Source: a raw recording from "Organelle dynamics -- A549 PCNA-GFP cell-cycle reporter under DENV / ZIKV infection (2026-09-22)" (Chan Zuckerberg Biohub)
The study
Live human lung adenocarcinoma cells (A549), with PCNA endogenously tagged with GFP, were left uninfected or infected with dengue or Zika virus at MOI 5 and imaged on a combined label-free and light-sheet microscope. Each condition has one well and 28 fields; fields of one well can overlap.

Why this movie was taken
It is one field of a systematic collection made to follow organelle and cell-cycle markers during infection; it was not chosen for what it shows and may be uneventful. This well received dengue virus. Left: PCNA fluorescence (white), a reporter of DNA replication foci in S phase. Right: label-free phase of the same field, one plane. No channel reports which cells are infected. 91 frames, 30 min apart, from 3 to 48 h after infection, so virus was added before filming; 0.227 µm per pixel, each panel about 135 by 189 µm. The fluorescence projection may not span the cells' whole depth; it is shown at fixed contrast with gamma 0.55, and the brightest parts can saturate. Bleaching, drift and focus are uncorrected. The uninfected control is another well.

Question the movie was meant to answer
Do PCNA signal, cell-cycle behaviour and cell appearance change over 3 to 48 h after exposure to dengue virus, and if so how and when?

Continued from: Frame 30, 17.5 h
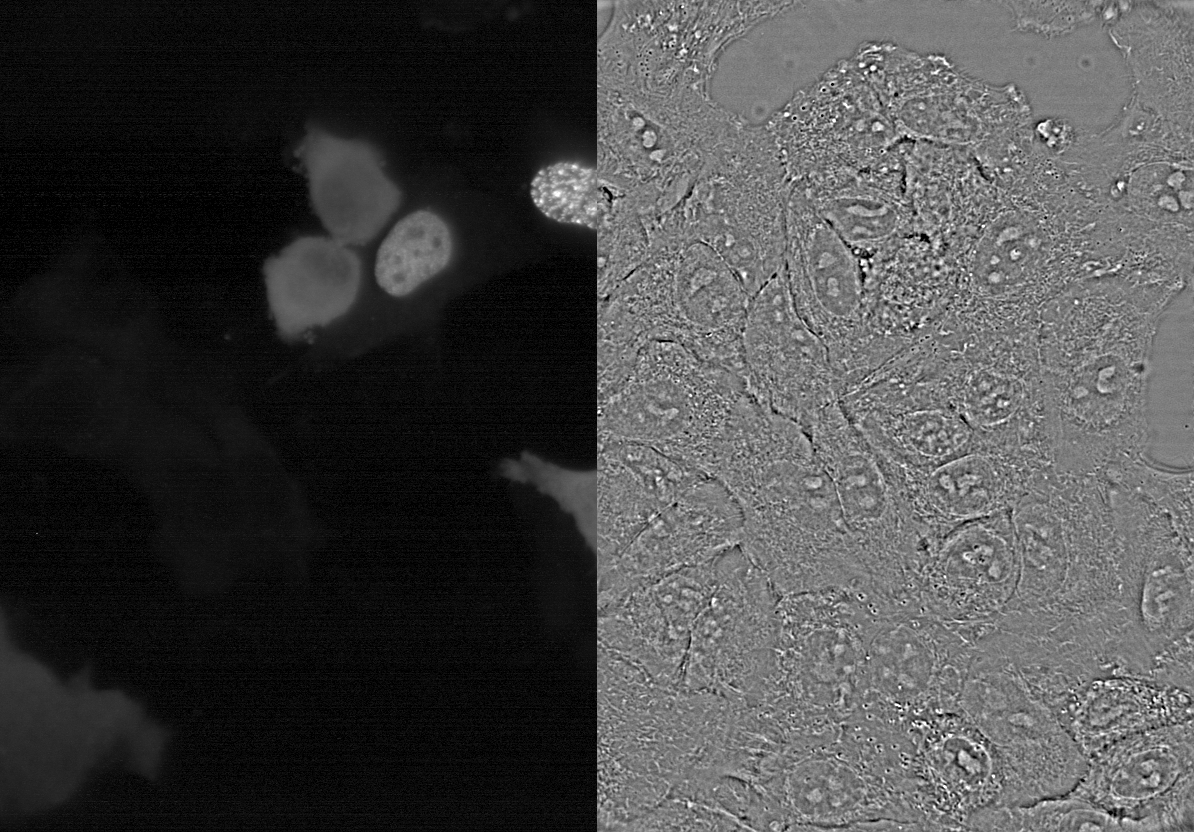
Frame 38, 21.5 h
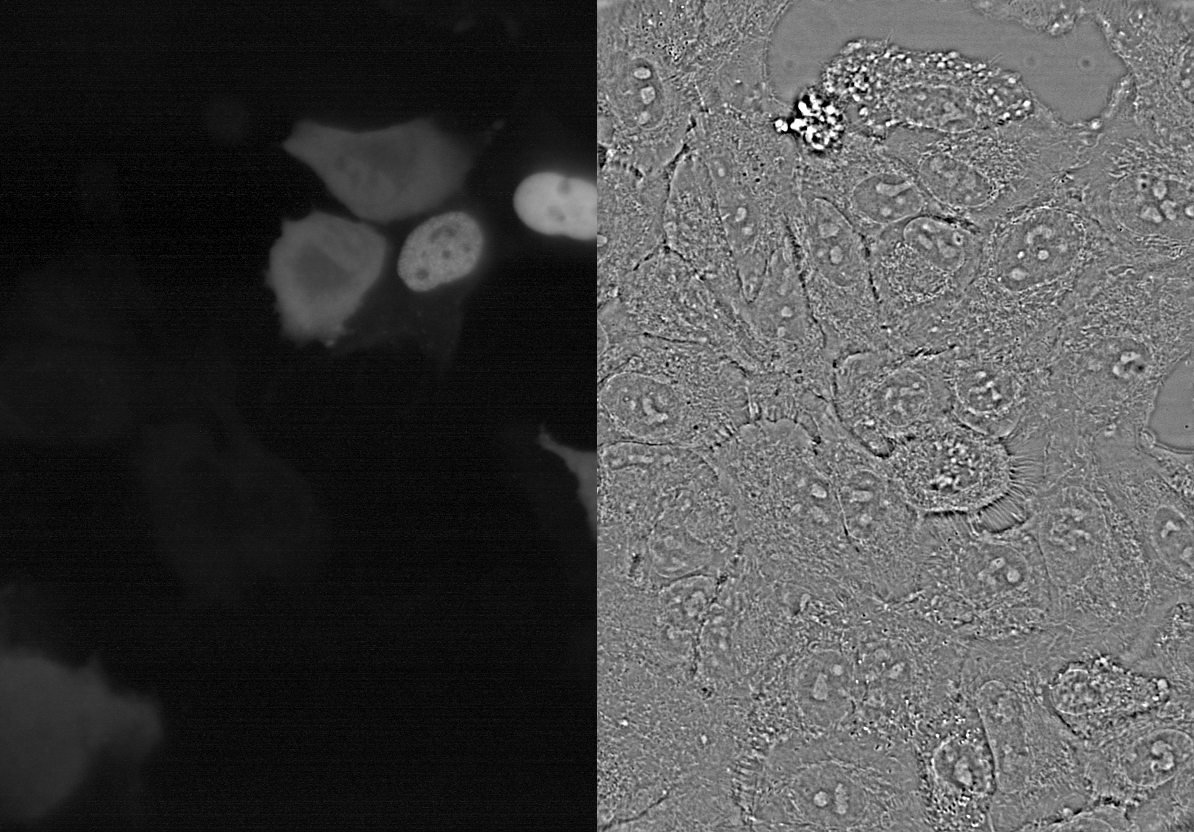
The lobed-nucleus cell finishes replicating its DNA and enters G2. Its PCNA gathers into large, bright late-S clusters by 19.0 to 19.5 h, keeps only tiny residual foci at 20.0 h, and is smooth around dark nucleoli from 20.5 h. S phase lasted about 16 h, long but completed in order. Its neighbour stays finely mottled, probably still in S about 10 h after entry.

The two tagged daughters respread, but their nuclei take PCNA back very slowly. At 18.0 h the nucleus holds only about 0.65 to 0.8 times the cytoplasmic signal; by 21.5 h it reaches about 0.95 in the lower daughter and 1.2 in the upper, against about 4 in a tagged G1 cell at the start. The dark zone left in the lower daughter lies beside its phase-visible nucleus, so it is probably organelle-rich cytoplasm. Reduced import, increased export or cytoplasmic retention is possible; infection is one unproven cause.

At the free edge, one of the earlier daughters collapses between 20.0 and 20.5 h into a highly refractile, fragmented cluster, probably the first cell death here. Its sister becomes vesicular. A left-hand cell rounds at 20.5 h and is dividing by 21.0 h, and a central cell thickens on retraction fibres at 21.5 h, probably entering mitosis.

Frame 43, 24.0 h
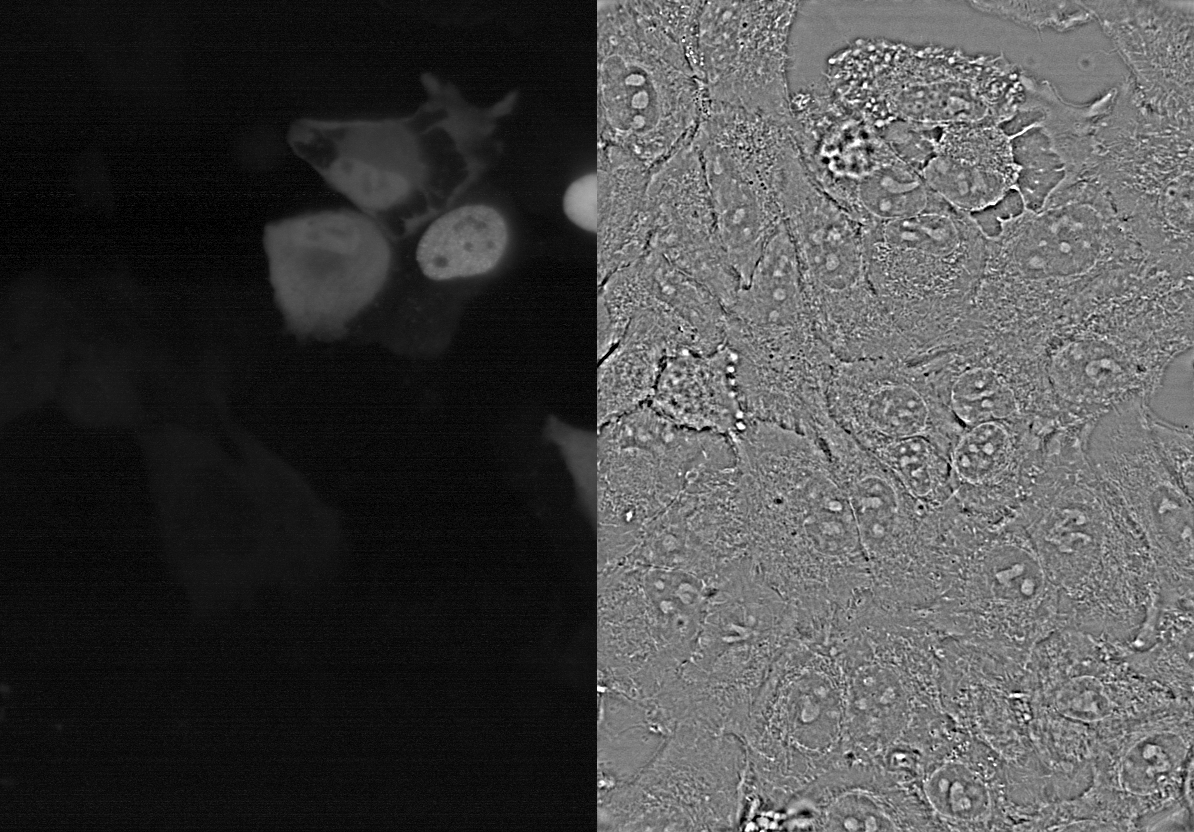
One tagged daughter opens large PCNA-free spaces in its spread margin while nearby cells still divide. By 23.5 h the upper daughter's margin is split into smooth spaces crossed by thin strands, which enlarge by 24.0 h. These are probably tears as a thin lamella retracts, or large fluid vacuoles. Viral injury is possible, as is local disturbance beside the dead-looking cluster. The vesicular free-edge cell persists.

Nuclear re-entry of PCNA continues but stays weak: about seven hours after division the nucleus holds nearly twice the cytoplasmic signal in the upper daughter, where the thinned cytoplasm may raise the ratio, and about the same as the cytoplasm in the lower. The neighbour stays finely mottled, probably in S about 13 h after entry; the lobed nucleus remains smooth, in G2.

A dim tagged cell at the lower left vanishes between 22.0 and 22.5 h, leaving bare substrate, so it retracted or detached. The central cell rounds and divides, and cells lower in the sheet and at its left edge round and probably divide too.

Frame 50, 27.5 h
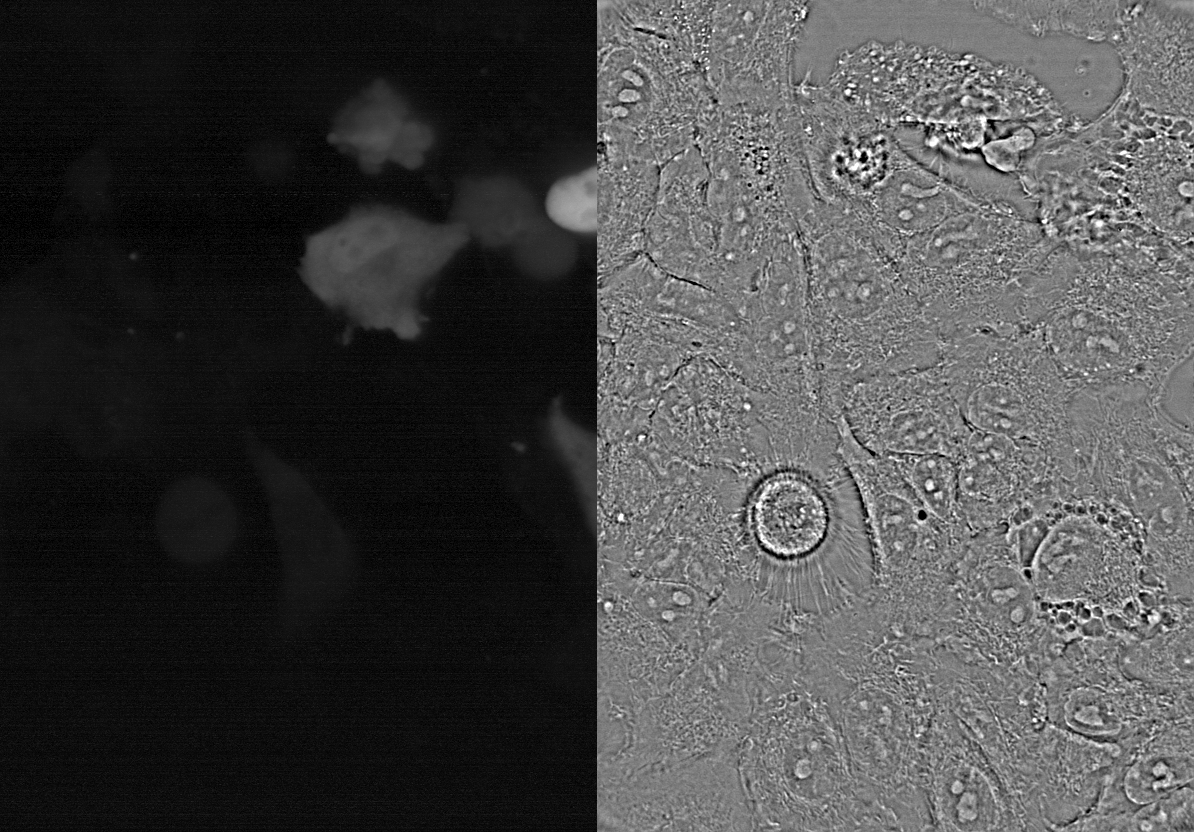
The neighbour that had been replicating its DNA now dies, the clearest cell death so far. Its mottled nucleus shrinks to less than half its area and brightens by 24.5 h as its cytoplasm blebs, and is a tiny ring by 25.0 h, fitting apoptotic condensation. By 25.5 h only dim, smooth balloons remain, so PCNA has probably leaked through a failing membrane, as in secondary necrosis.

The upper daughter closes its marginal gaps by 26.5 h, so those openings were reversible. Between 27.0 and 27.5 h it collapses into a blebbed lump without a distinct nucleus, probably dying too. Its sister stays spread, with PCNA slightly enriched in the nucleus.

An untagged cell in the lower right of the sheet develops a ring of vacuole-like vesicles from 26.0 h. A faintly tagged cell rounds on retraction fibres at 27.5 h, probably for mitosis.

Injury is thus accumulating after 24 h. Late dengue damage would fit, but light stress or death spreading between neighbours could too.

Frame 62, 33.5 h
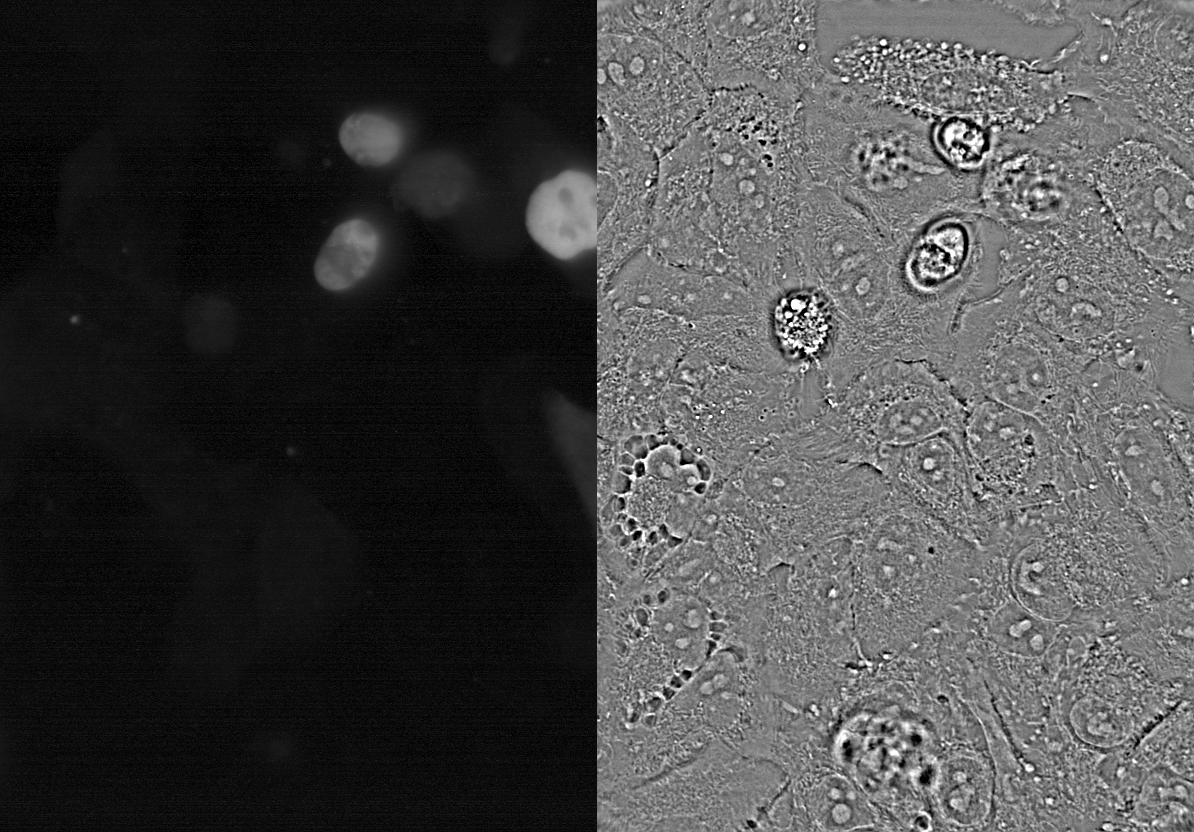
Both tagged sisters are now dying, about three hours apart. The upper one keeps blebbing through 29.5 h and then settles into a smooth, shrunken ball. The lower one stays spread through 30.0 h, collapses into a blebbed mass by 30.5 h, turns angular with thin processes at 32.0 h and is smooth by 32.5 h. This sequence fits apoptosis, with actomyosin-driven blebbing and then compaction. Unlike the dead neighbour, both retain PCNA-GFP, so their membranes have probably not failed. A stress inherited from the mother, infection or local signals could link the deaths.

The formerly lobed nucleus, never wholly out of view, remains smooth around its nucleoli. Its G2 now lasts 13 h, against about 2 h in the first cell, suggesting delay or arrest.

A faintly tagged cell balls up with coarse blebs at 32.0 h and persists, probably dying. The cell rounded at 27.5 h has respread, so it left mitosis, and a lower cell that rounds on retraction fibres at 30.5 h is two cells by 31.0 h. Division therefore continues beside death.

The 27.5 h vacuole ring disappears by 29.0 h; similar rings then form at the left and in a central cell. Most of the sheet remains intact.

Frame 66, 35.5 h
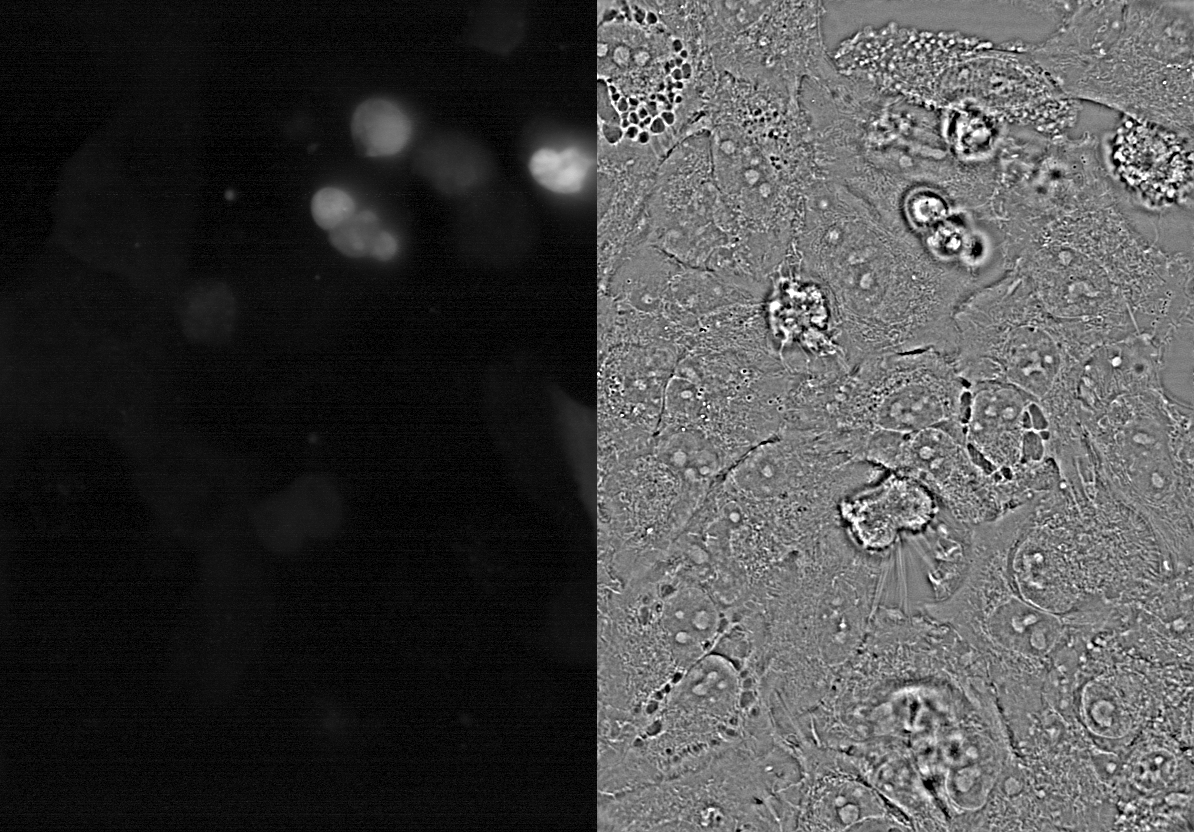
The last bright tagged cell of the central group, the formerly lobed one held in G2, now appears to be dying. Its nucleus stays large and smooth around nucleoli through 35.0 h; by 35.5 h it has shrunk into a bright, lumpy mass inside a contracted, coarsely granular cell that has bared the substrate beside it. Mitosis should have spread PCNA through the cell and excluded it from the chromosomes, so apoptotic condensation is likelier. The cell spent about 14.5 h in G2 without dividing. Unresolved DNA damage or infection could explain that.

The lower dying sister constricts into two or three PCNA-containing lobes, probably forming apoptotic bodies, while the upper remains a compact ball.

Division nevertheless continues. A faintly tagged central cell is spread at 34.5 h, rounded on retraction fibres at 35.0 h and a furrowing, blebbing pair at 35.5 h.

One left vacuole ring clears as others form in the upper-left and central cells, again favouring reversible swelling. Death is therefore selective, though bright tagged cells are too few to implicate dengue.

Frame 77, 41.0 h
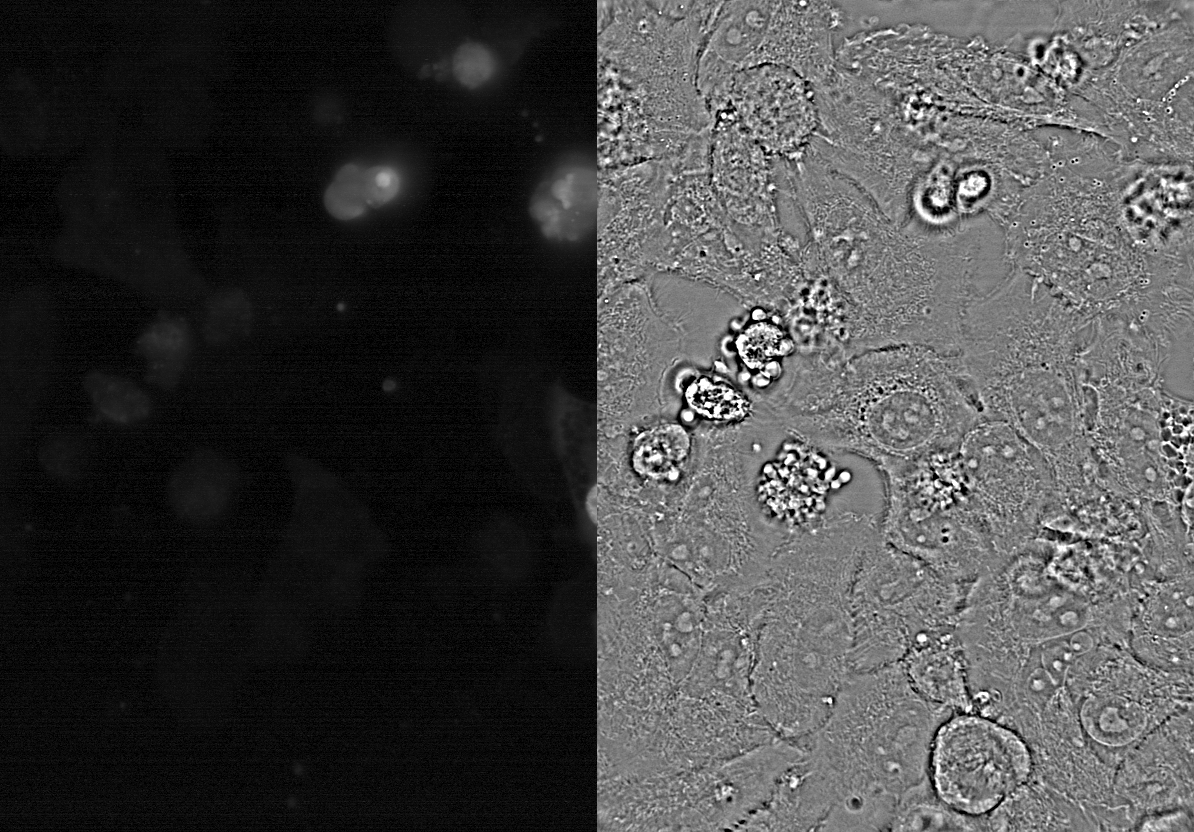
Cell death now spreads beyond the bright tagged cells to a local group of faintly tagged or undetectably tagged ones. Beside the older granular ball at the left, one spread cell collapses into a blebbed ball by 38.0 h and there are three by 38.5 h, each a blebbed ball with no rounded mitotic stage before it, so separate neighbours probably died within an hour. By 41.0 h the cluster is refractile beside newly bare substrate, and two more nearby cells have balled up since 40.0 h. Such clustering could reflect local viral spread, shared ancestry or signals from dying neighbours.

The vacuolated upper-left cell contracts at 36.0 h and leaves a granular mass, so heavy vacuolation is not always reversed. The last bright cell confirms its apoptotic reading: its PCNA mass breaks into bright-rimmed lobes by 36.5 h, then swells into a dimmer balloon holding fragments by 39.0 h, probably secondary necrosis. The lower sister remains compact and PCNA-positive; the upper shifts and shrinks.

Division still succeeds. The pair dividing at 35.5 h has flattened by 36.5 h, an upper-left cell shows a metaphase plate at 40.5 h and is dividing by 41.0 h, and a cell low in the sheet loses its nucleoli at 40.5 h and rounds for mitosis at 41.0 h. The late timing fits dengue injury but cannot establish it.

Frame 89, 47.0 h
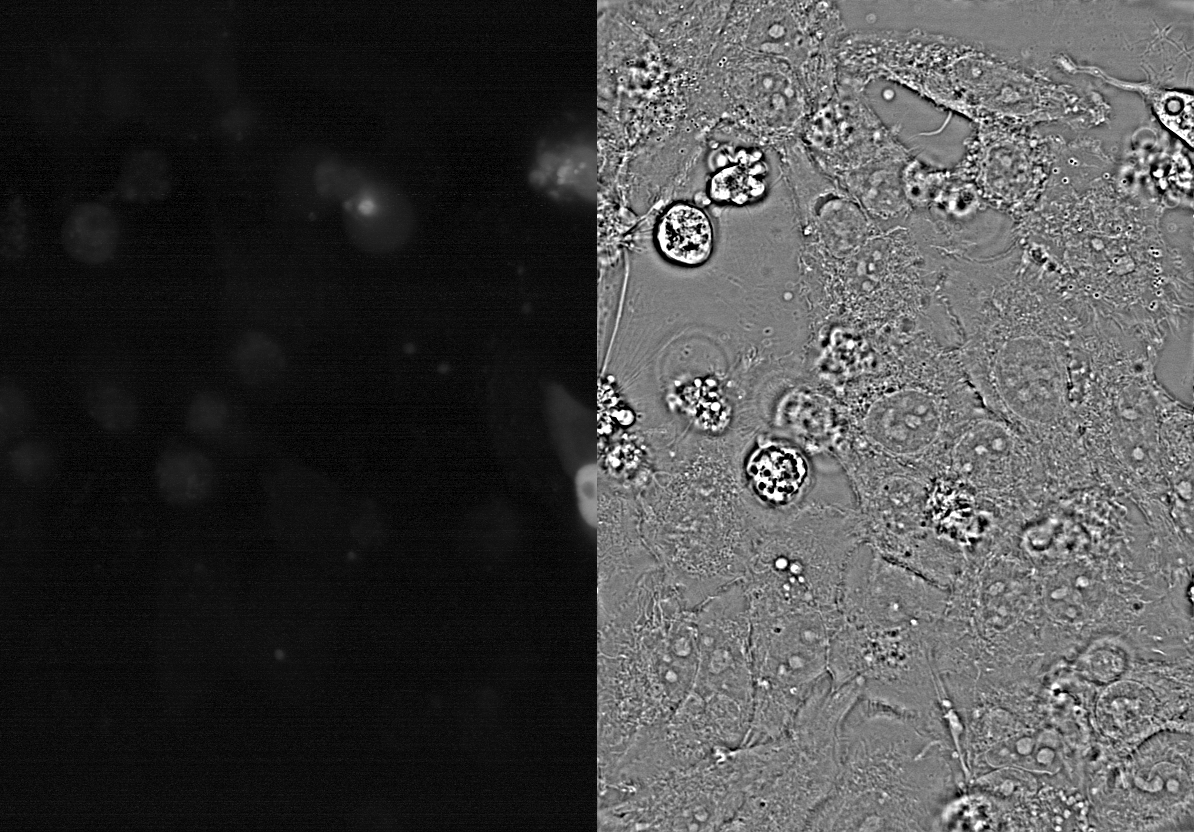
Dying cells now lose membrane integrity while a new pair of cells collapses. The lobed PCNA-positive body, presumably the lower sister, is still compact at 41.5 h and by 42.0 h has ballooned into two smooth, dimmer spheres around one bright condensed remnant, losing refractility and fading by 47.0 h. This fits apoptosis passing into secondary necrosis, with water entering and soluble PCNA leaking out. The left-hand cluster persists, and one granular remnant gains a pale balloon.

At the upper left, a granular cell contracts at 44.0 h; two blebbed bodies occupy the site by 45.0 h, then shrink into refractile balls that have not respread by 47.0 h. Death following division is possible, as is death of two neighbours. The sheet had nearly closed over its substrate, and here it opens again.

Division still succeeds in three other cells: blebbing pairs at 43.0 and 44.0 h respread, and a lower cell in metaphase at 44.5 h is two flattening daughters at 45.0 h. One 43.0 h daughter carries a ring of vacuoles that clears by about 45 h, and a tagged cell at the right edge loses its PCNA-free vacuoles by 44.0 h, again reversible changes. Much of the sheet survives; late dengue injury remains plausible but unproven.

